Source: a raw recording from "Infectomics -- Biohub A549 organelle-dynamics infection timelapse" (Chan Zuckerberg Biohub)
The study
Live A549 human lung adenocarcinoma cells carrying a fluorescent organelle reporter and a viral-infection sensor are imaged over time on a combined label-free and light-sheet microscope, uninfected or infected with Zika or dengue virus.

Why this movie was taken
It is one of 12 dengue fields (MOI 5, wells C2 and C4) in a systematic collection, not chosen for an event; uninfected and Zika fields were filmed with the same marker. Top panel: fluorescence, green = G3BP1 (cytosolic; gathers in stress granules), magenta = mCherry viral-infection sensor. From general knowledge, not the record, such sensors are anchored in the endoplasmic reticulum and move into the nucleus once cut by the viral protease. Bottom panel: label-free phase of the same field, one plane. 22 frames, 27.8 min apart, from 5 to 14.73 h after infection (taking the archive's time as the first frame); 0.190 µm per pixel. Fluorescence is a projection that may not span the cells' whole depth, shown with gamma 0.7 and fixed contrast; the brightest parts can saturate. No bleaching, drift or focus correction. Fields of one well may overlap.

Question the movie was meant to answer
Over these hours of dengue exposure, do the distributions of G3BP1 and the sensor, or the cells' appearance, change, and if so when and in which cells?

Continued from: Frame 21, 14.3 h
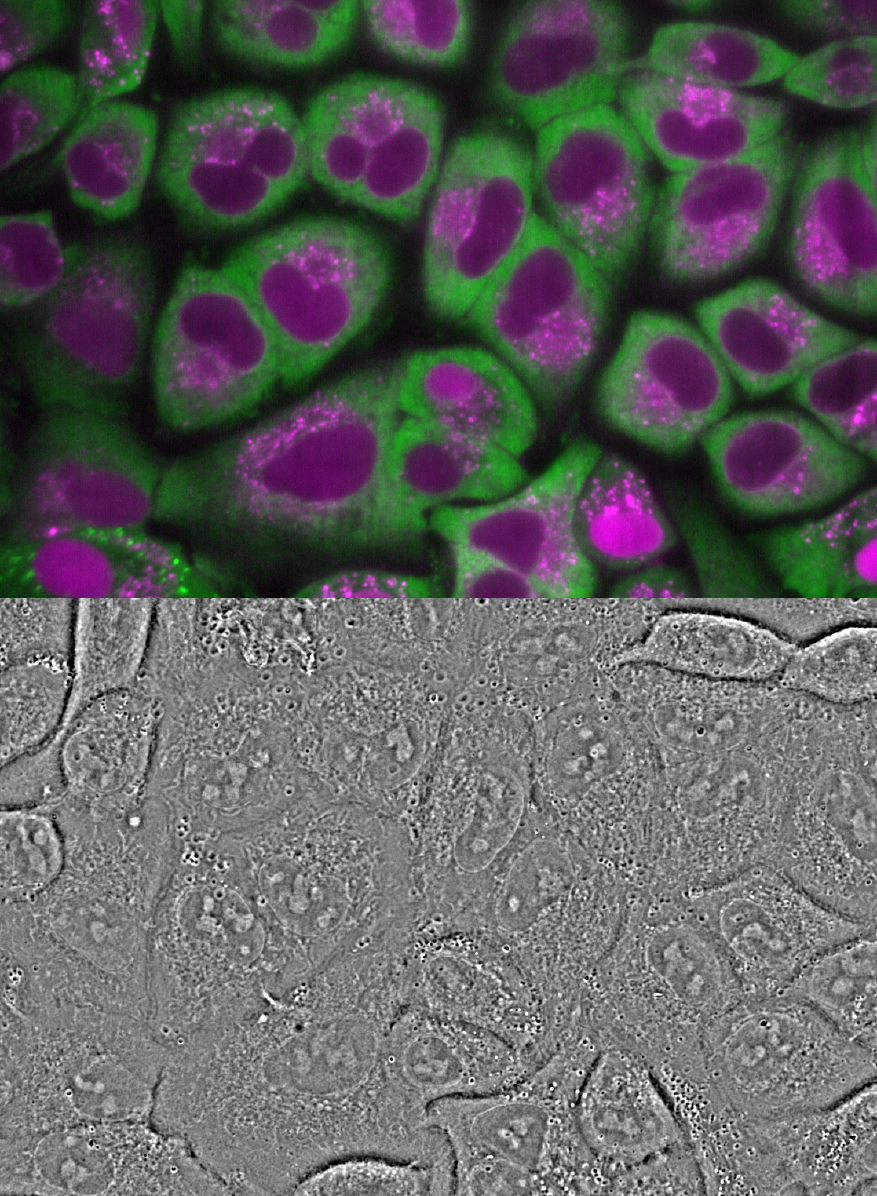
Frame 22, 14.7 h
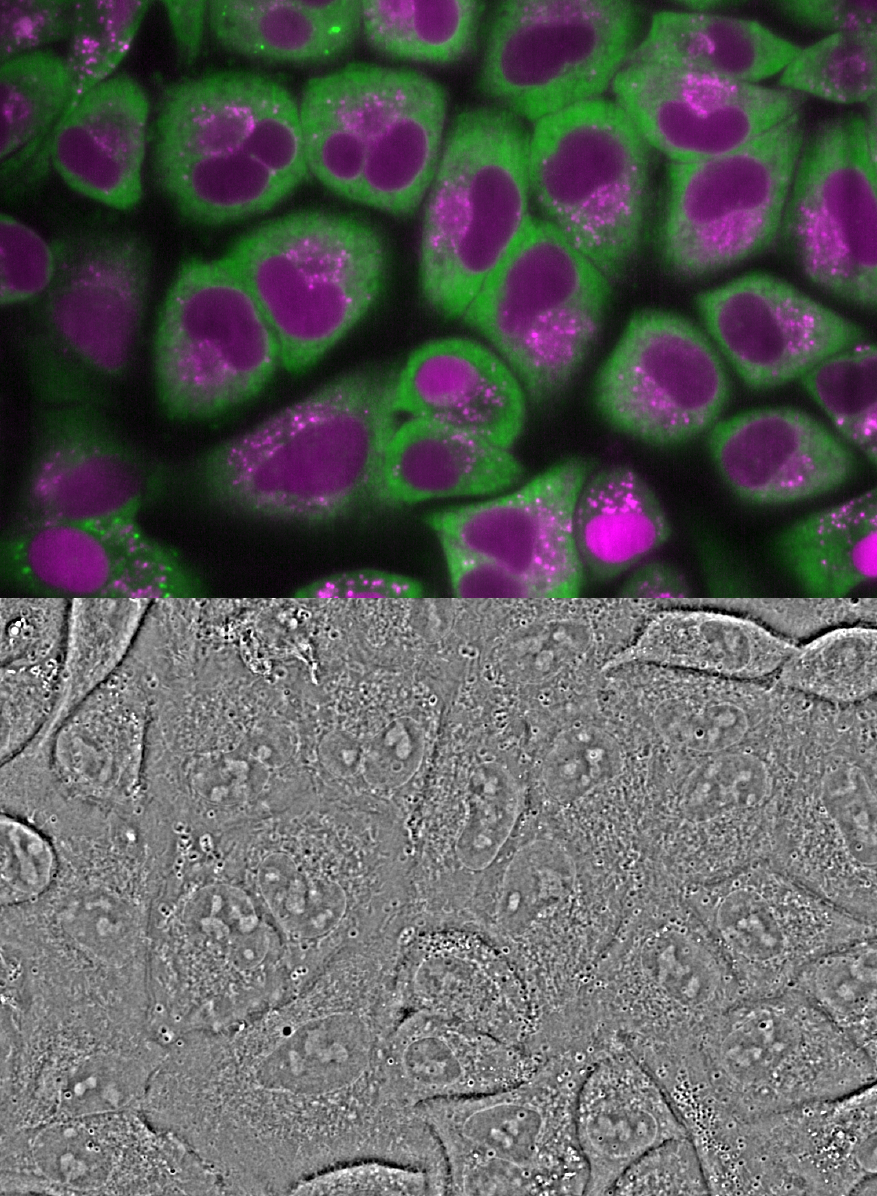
The upper-edge cell that briefly condensed G3BP1 near 8 h now does so a second time: its cytoplasm, smooth at 14.3 h, holds one large bright focus and a few smaller ones. The condensates are fewer and larger than before. Repeated assembly suggests that this cell's translation is stalling intermittently, although G3BP1 reports that only indirectly. Its nucleus is no richer in sensor than those of its neighbours, so nothing links this to viral protease, and one final frame cannot show whether the foci last. The lower-left cell keeps its foci beside a sensor-rich nucleus, though they look fewer. Partial disassembly is possible, but G3BP1 also fades from thin lamellae that phase shows still spread, so the fluorescence plane has probably shifted upward.

The upper central daughter keeps its mCherry-rich nucleus while its sister remains dimmer, so that difference is stable and still favours cleavage. The lower-right nucleus and lower-edge daughter are brighter still.

By 14.7 h, strong responses are confined to a few cells and the two reporters change largely independently. Most cells keep diffuse G3BP1, modest nuclear mCherry and intact morphology, which fits early or uneven infection, or a sensor that reports late, but does not show they are uninfected.

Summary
A549 cells make G3BP1, which condenses when translation initiation stalls, and an mCherry sensor whose nuclear entry should report viral protease activity. The cells keep dividing: mitoses finish near 5.5, 8.7-9.2, 9.6, 10.6 and 11.5 h, and two more by 12.9 h, and most daughters visibly respread. Mitotic blebbing resolves, so it was not apoptosis.

Changes appear cell by cell. The lower-right nucleus gains mCherry from about 7 h, rising some eightfold by 14.7 h without dividing, while its cytoplasm loses diffuse sensor. The lower-left nucleus about doubles between 7.3 and 14.7 h. A lower-edge daughter fills its nucleus from 11.9 h, and the upper central daughter more than doubles between 11.5 and 14.7 h. G3BP1 condenses in three cells: at the upper edge briefly at 7.8-8.2 h and again at 14.7 h; at the lower edge from 11.0 h, still bright at 13.3 h and gone by 14.3 h; and at the lower left from 12.9 h to the end. Most cells look healthy throughout, with no obvious cytopathic damage.

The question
Partly yes. Both reporters change, but strongly in only a few cells: the sensor from about 7 h in one cell and mostly after 11 h in others, G3BP1 from 7.8 h. The strong nuclear rises are probably dengue protease activity: three uninfected fields show no comparable brightening, a second dengue field of the same well shows many bright nuclei by 14.7 h, and a similar reporter began to enter nuclei about 8 h after dengue infection (PMC9640912). Most other nuclei also brighten about 1.6-fold between 11.5 and 14.7 h, but the few uninfected nuclei that could be followed rose about 1.1- to 1.6-fold, so this smaller change cannot be assigned to virus. G3BP1 foci filling a cell were not seen in the uninfected frames inspected, yet they are too rare here to attribute. Cell appearance changes mainly through division and motility, which uninfected fields also show. No infection stain confirms which cells are infected.

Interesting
1. Sisters diverge: the upper central daughter becomes mCherry-rich, starting about six hours after division, while its sister lags. Unequal inheritance of virus or replication membranes, or chance differences in replication, could explain this. The divergence is clear; the cause is a guess. Tracking sister pairs, then staining NS3 or double-stranded RNA, with a cleavage-resistant sensor as control, would test it.

2. G3BP1 condensation is uncoupled from sensor entry: two cells' foci come and go without a mCherry-rich nucleus, one of them twice, another's last beside one, and the lower-right and upper central cells have mCherry without foci. Intermittent stalling of translation, other stress or reporter overexpression could explain this. I am fairly confident of the pattern, though from few cells. Cycloheximide, endogenous eIF3 or TIA-1 staining and faster imaging would help.

3. Sensor puncta sit inside ring-like young nuclei, then move aside. Chromosomes may re-form nuclei around centrosomal Golgi or endolysosomes. This is moderately certain from projections. Confocal imaging with lamin, Golgi and lysosome markers would test it, including whether it persists as nuclear notches.

